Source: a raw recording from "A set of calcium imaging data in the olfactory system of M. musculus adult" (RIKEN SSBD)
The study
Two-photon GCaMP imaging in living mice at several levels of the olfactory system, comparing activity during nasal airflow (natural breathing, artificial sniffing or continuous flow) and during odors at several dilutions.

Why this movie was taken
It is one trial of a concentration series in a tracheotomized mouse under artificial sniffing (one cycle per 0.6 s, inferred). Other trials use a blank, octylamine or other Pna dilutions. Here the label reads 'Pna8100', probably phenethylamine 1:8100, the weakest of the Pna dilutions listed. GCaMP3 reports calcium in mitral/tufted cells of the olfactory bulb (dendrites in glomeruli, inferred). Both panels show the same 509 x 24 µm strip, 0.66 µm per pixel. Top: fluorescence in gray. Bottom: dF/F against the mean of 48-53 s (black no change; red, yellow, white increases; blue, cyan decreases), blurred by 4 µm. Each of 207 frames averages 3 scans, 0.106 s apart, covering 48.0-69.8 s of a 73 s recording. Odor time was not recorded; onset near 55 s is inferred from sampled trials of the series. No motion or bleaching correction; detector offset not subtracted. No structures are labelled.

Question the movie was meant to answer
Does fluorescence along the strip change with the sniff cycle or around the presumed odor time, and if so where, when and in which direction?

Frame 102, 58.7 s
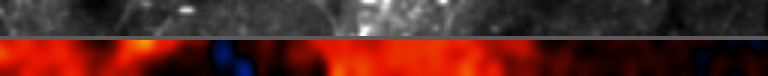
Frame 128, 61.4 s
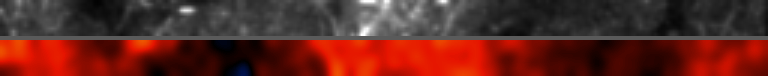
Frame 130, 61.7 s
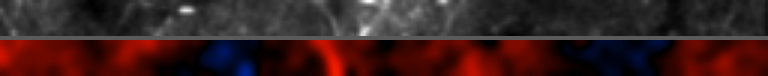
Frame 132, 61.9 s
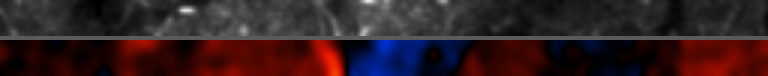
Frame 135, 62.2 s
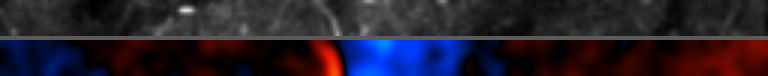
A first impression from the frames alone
A curved neurite stays active, and may brighten further, after the neighbouring tufts collapse. The process is hard to see before odor, emerges along the domain's edge during the response, and is distinct by 61.4-61.7 s. When the middle collapses, its dF/F appears to increase from 61.7 to about 62.2 s, then fades to baseline by about 63.6-64.0 s. It sits directly beside tissue that is 24-30% below its mean. GCaMP3 decay at the speed seen in the middle would not explain about 2 s of persistence, so slow calcium clearance alone seems strained. Continued firing, an offset burst, or a dendrite belonging to another glomerulus would fit better. It may be an apical dendrite trunk or a tufted-cell process released from inhibition. The notes interpret it only as slow clearance.

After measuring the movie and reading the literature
Nerve fiber brightens as its neighbors go dark
In one mouse's smell center, one thin nerve process became brighter for about a second just as the tissue beside it went dark (presumably when the odor ended), clearly in two of three trials with one odor, doubtfully in the third, and not in a trial with another odor or a blank.

What cannot be tested comes first. These files hold no odor times, no z-stack and no electrical recording, so cell identity, spiking and the cause of the change are open. The evidence is one process in one mouse, with three Pna trials, one octylamine trial and one blank.

The olfactory bulb relays smell through mitral and tufted cells, whose dendrites gather in glomeruli. Here a thin curved process lies at the left edge of the middle domain. It is nearly invisible before about 56 s, glows moderately during the response and stands out as the domain collapses near 61.5 s.

It does brighten. Uncorrected light on the line goes from 60.4 to 72.8 while the left flank falls from 40.6 to 36.9 and the right from 52.3 to 26.2. Losing haze can only lower that value. The rise is positive in 72 of 72 choices of mask and window, and the same contrast inside the plateau never is. It begins as the tuft falls and then decays with a time constant near 1.0 s; one decay from 61.4 s fits badly.

Across trials the raw rise is clear in 2 of 3 Pna trials (+11.2 and +7.4). In Pna 1:900 it is +2.1 ± 1.4 and depends on the choices made; only the background-corrected signal rises. Octylamine (-1.4) and the blank (-3.5) show no raw rise, though the blank has a small corrected bump and a weak tuft response of its own. The top end of the line barely rises here and falls in the other two Pna trials. The weakest dilution gave the largest peak, so trial order may matter.

Could processing have made it? Three-scan averaging, smoothing and the fixed display act equally in all trials, and smoothing would pull the line toward its falling neighbors. Undoing the display gamma makes no difference. dF/F coloring and local contrast do exaggerate the line beside a dark domain, so I rely on raw gray values. The strip did not move measurably.

The first reader was right that it brightens and that slow clearance alone fails here. Continued firing with sniff-locked crests is not shown, and the apical-trunk identity is a guess. Release from inhibition or rebound is plausible; input from another glomerulus or an air-switch effect is nearly as likely.

The nearest paper opened, PMC4219419, reports occasional off-responses in mitral cells and none detected in external tufted cells; PMC3578271 reports them in a few percent of juxtaglomerular neurons. What remains new is one neurite doing this beside a tuft that drops below baseline. The source paper was not found.

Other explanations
1. Slow clearance alone: about 5% in this movie. FOR: decay after the peak (tau 1.0-1.1 s in Pna) and octylamine (2.7-3.3 s) are ordinary slow decays. AGAINST: 72 of 72 choices show a raw rise here, 97% in Pna2700; single-exponential RMSE 8.0 vs 2.7. In Pna900 raw data do not exclude it.
2. Unmasking by loss of neuropil haze: about 10% as the whole story here, about 40% in Pna900. FOR: local contrast near the domain edge is biased by +13 to +17. AGAINST: it cannot raise uncorrected light.
3. Depth or lateral shift: about 3%. AGAINST: at most 0.15 px, correlation 0.99, stable reference spot. A shift confined to the line's surroundings was not tested (no z-stack).
4. Input from another, slower glomerulus or an air-switch pulse at odor end: about 35%. FOR: the line lags at onset, responds to both odors; the right end of the strip brightens near 61.5-62 s in 3 of 3 Pna trials; small corrected bump in the blank. AGAINST: octylamine shows no clear rise at the same switch.
5. Interneuron or non-neuronal process: about 10%. FOR: slow, little sniff modulation. AGAINST: M/T labelling, itself inferred in the record.

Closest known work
Nearest: PMC4219419 (opened at matching passages): in vivo two-photon imaging in mouse bulb; mitral cells occasionally showed off-responses, rarely seen in glomerular interneurons, none in almost 1000 external tufted cell-odor pairs. Same: OFF calcium responses in bulb output cells. What is left as new: only that one neurite bordering a glomerulus does it while that tuft drops below baseline, under artificial sniffing.
PMC3578271 (opened at passages): juxtaglomerular neurons with offset-locked calcium increases, tested with three durations; 3% of responding cells, 2% of glomeruli. Different: dye-loaded juxtaglomerular cells; the process here also has an ON response, and duration was not varied.
PMC6397952 (opened at passages): a subset of M/T cells responds to concentration decrements. Different: spikes and concentration steps.
PMC8059884 (opened at passages): prolonged and suppressive glutamate signals onto M/T cells; cites rebound discharge work. Different: glutamate sensor.
PMC3610170 (opened at passages): apparent offset responses from sniff bursts in awake mice; artificial sniffing makes that unlikely here (inference).
PMC5890244 (opened at passages): sister M/T cells differ; only the first sniff analysed, so offset is untested there.

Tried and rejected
Lateral or depth shift: no support. Saturation: no support. Choice of mask or window: does not explain Pna8100 or Pna2700, does matter for Pna900. Gamma inversion: native 8-bit values give the same rise (+11.6, +7.7, +2.3; octylamine -1.6, blank -4.0). Decay from 61.4 s: poor fit in 3 of 3 Pna trials. Ridge contrast as sole evidence: rejected as edge-biased. Sniff crests after collapse: not established; antiphase modulation of the corrected trace is probably made by subtraction.

